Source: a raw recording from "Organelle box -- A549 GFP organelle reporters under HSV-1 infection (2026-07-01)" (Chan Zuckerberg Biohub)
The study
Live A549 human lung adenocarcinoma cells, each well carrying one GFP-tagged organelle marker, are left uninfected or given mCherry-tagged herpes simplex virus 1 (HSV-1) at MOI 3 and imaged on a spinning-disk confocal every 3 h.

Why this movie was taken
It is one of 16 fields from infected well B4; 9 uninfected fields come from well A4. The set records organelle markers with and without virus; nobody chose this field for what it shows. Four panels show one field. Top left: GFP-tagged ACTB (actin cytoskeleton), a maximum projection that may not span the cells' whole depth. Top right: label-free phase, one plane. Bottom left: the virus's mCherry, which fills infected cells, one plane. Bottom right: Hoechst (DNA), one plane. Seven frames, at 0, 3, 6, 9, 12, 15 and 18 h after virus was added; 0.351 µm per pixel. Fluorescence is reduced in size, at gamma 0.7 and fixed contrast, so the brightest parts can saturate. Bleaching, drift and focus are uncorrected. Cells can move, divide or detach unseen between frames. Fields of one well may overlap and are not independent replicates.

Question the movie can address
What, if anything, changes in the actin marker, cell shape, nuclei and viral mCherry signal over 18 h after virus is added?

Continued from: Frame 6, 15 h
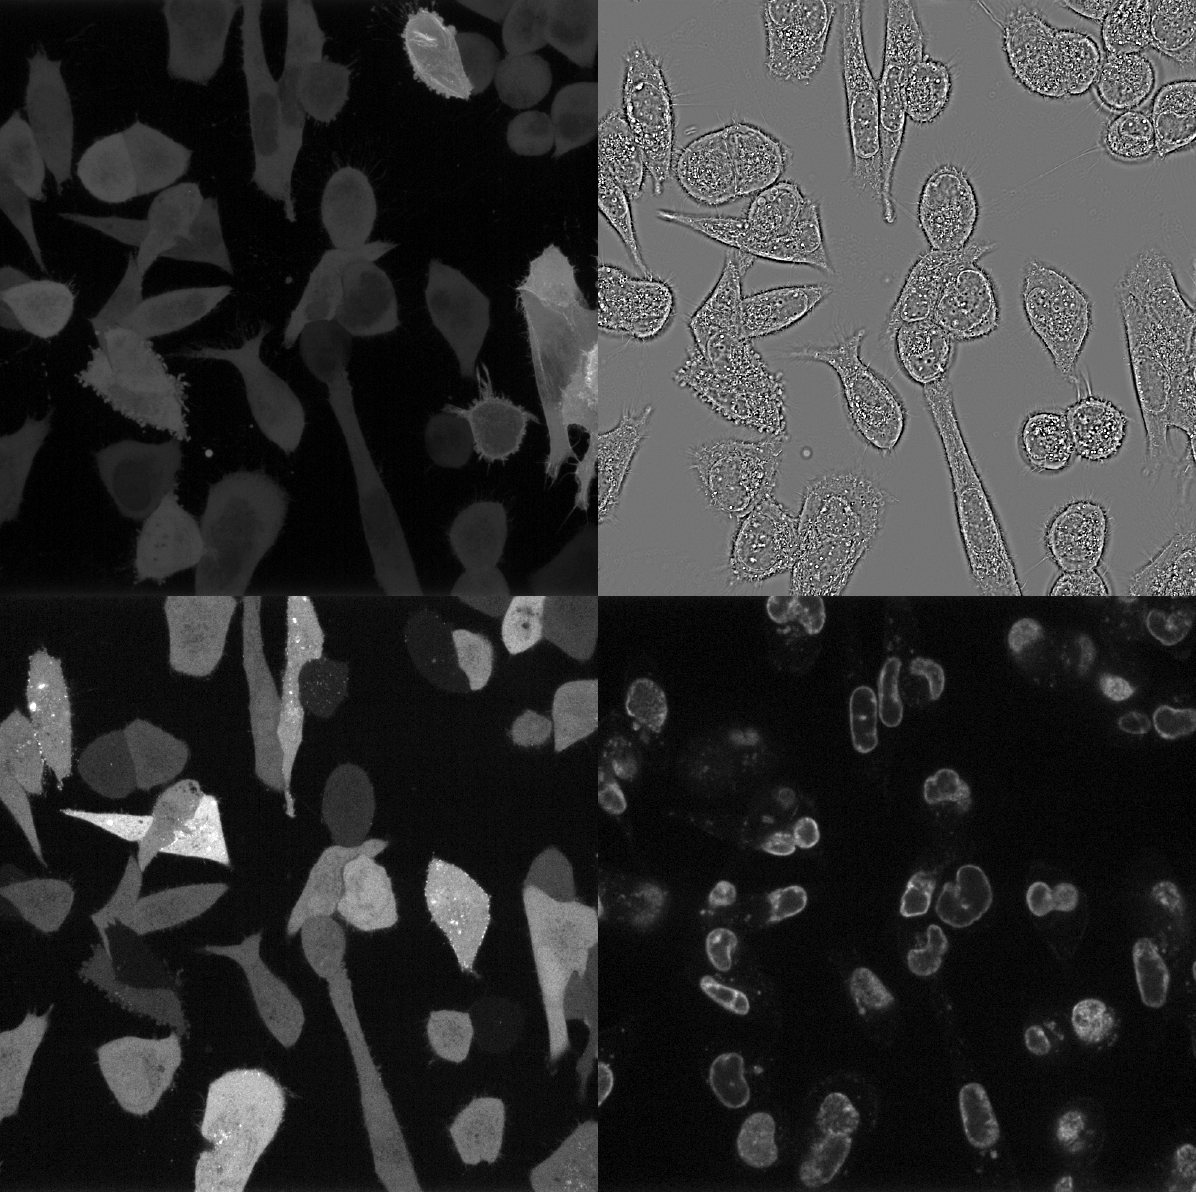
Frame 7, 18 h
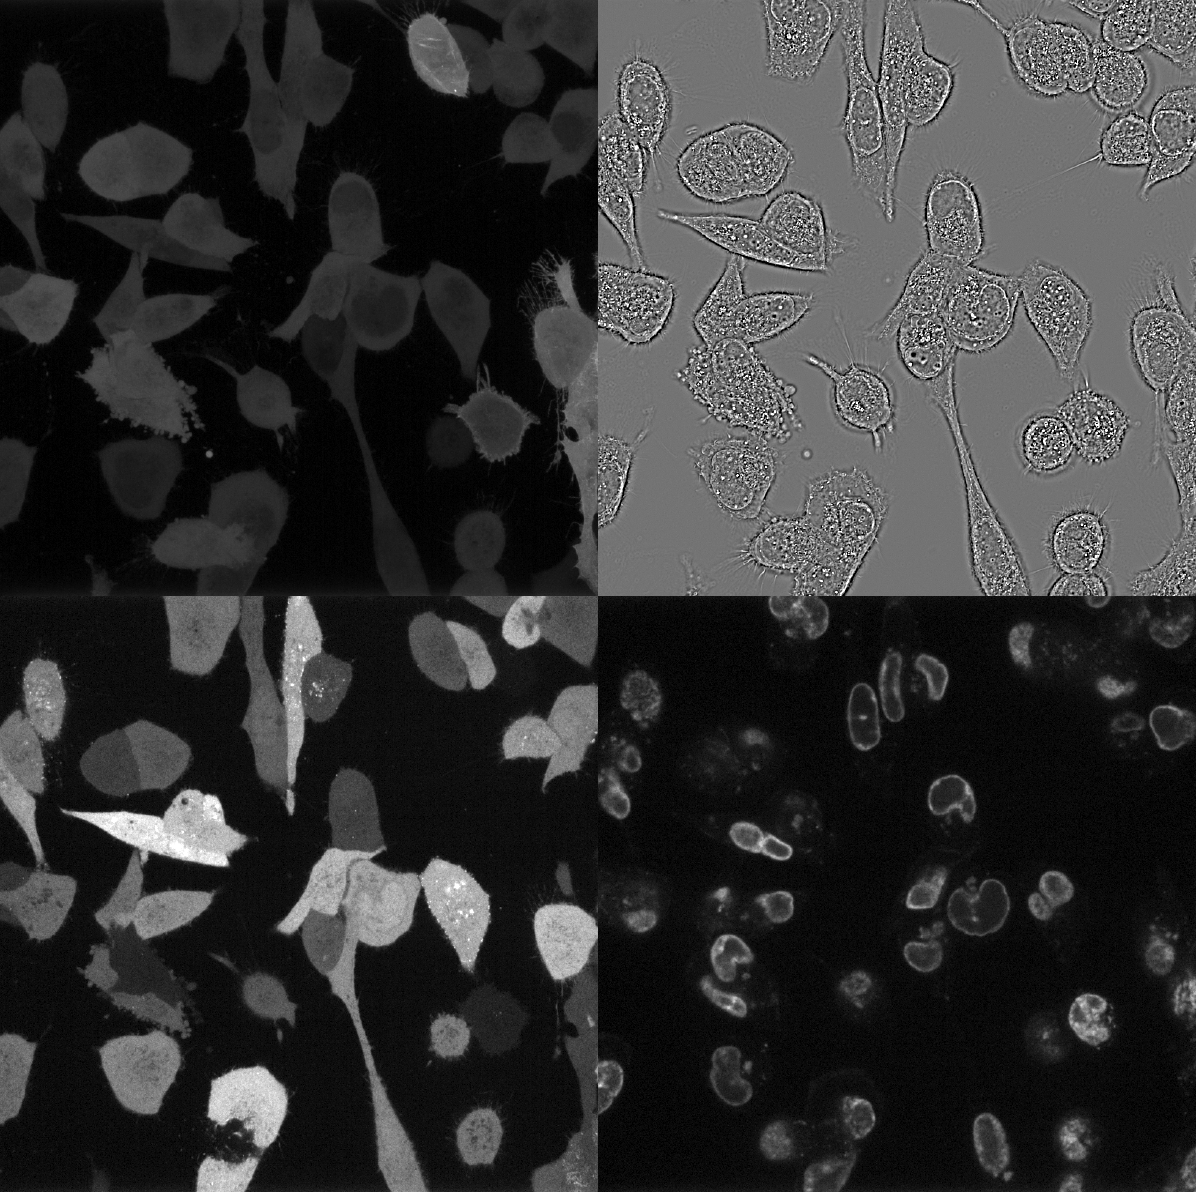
Infection is now moving deeper into its programme in most cells rather than recruiting many new ones. mCherry has risen in the upper-central oval cell, parts of the central cluster and the broad lower producer, while the first positive cell is close to a plateau. The oval cell's nucleus changed from clumped, lobed Hoechst to a rim around a dim interior within 3 h, and the thin-rimmed central nucleus has reached about 350 µm² in section, both consistent with growing replication compartments. mCherry is also uneven within that nucleus, perhaps following its internal compartments.

Progress remains uneven. The spiky cell's reporter has about doubled but is still faint, and dark voids now interrupt its bright chromatin, possibly early replication compartments. Another cell, still without detectable mCherry, has slid across the broad lower producer, excluding its signal there.

Several infected cells are contracting: the forked spindle has balled up, the tapered cell has rounded again, and one of the ACTB-GFP-bright pair has compacted, leaving branched retraction fibres. Uninfected fields are by now almost confluent, so contraction goes with virus exposure. Median ACTB-GFP has fallen by about a fifth since 9 h at constant cell cover, against at most 8% in uninfected fields. That suggests real loss of tagged actin, perhaps because HSV-1's vhs nuclease destroys host mRNA (PMC7925104); thickness changes may contribute.

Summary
HSV-1 delivers its genome to the nucleus, where viral genes are expressed and viral DNA replicates; the mCherry reporter shows when expression becomes detectable. At 0 h the A549 cells formed a spread, gapped sheet with no mCherry. One cell was faintly positive at 3 h and about four clearly so at 6 h, with several more just above background. Well over a dozen were positive at 9 h, and nearly all by 12–15 h, at very different levels. This staggered rise fits one inoculum progressing at different speeds, though later spread between cells is possible. Early producers kept brightening, ever more slowly.

Cells contracted on a different schedule. Cell cover fell from about 79% at 0 h to 51% at 6 h and 40% at 9 h, then held; many cells narrowed or rounded before detectable mCherry, leaving ACTB-GFP-rich retraction fibres. Uninfected fields instead spread to near confluence. Some infected cells later respread and others contracted again, so actin remained dynamic. Inside positive nuclei, Hoechst increasingly formed a rim around a dim interior, consistent with growing replication compartments displacing chromatin. At 18 h a few cells were still dark or barely lit.

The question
The movie answers most of it. mCherry rises from none (0 h) to nearly field-wide (12–18 h), and broad cells become spindles or round cells (mostly 3 to 9 h). Nuclear rims appear in the earliest producer by 6 h and in many positive cells by 9–18 h; in the upper-central oval cell the change falls between 15 and 18 h. Actin is redistributed into contracted cortices, spikes and retraction fibres. ACTB-GFP also dims by about a fifth from 9 to 18 h, against at most 8% in uninfected fields, so bleaching alone does not explain it, though cell thickness might contribute. Contraction occurred in all three infected fields compared and none of three uninfected ones. It therefore goes with virus exposure, but with one well each the link is not proof, and the step responsible is unknown. Cells may also have moved or been replaced between frames.

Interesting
1. Many cells contracted by 6 h, before detectable mCherry, while uninfected cells spread. Incoming virion proteins, early viral proteins or neighbour signals could act first. The timing is clear, the cause is not. Compare UV-inactivated virus, mock inoculum and an immediate-early protein stain such as ICP4.

2. The central infected nucleus grows in section from about 245 µm² at 12 h to 315 at 15 h and 350 at 18 h, with uneven mCherry inside by 18 h. Replication compartments may be expanding it; in Vero cells HSV-1 enlarges nuclei by 12–16 h (PMC6832731). Confidence is moderate, since single planes can mislead about size. Test with z-stacks, ICP8 staining and a viral polymerase inhibitor.

3. A few cells lag: the spiky cell is barely lit at 18 h, and the cell overlying the broad producer has no detectable mCherry. They may have escaped the inoculum (about 5% expected at MOI 3), or restrict the virus. Between 9 and 12 h both kept their ACTB-GFP while strong producers dimmed, which hints that actin loss follows viral expression, perhaps through host shutoff. The lag is clear in the spiky cell, but the explanations are guesses. Test by longer, denser tracking with staining for viral genomes and ICP4, and with a vhs-deficient comparison.

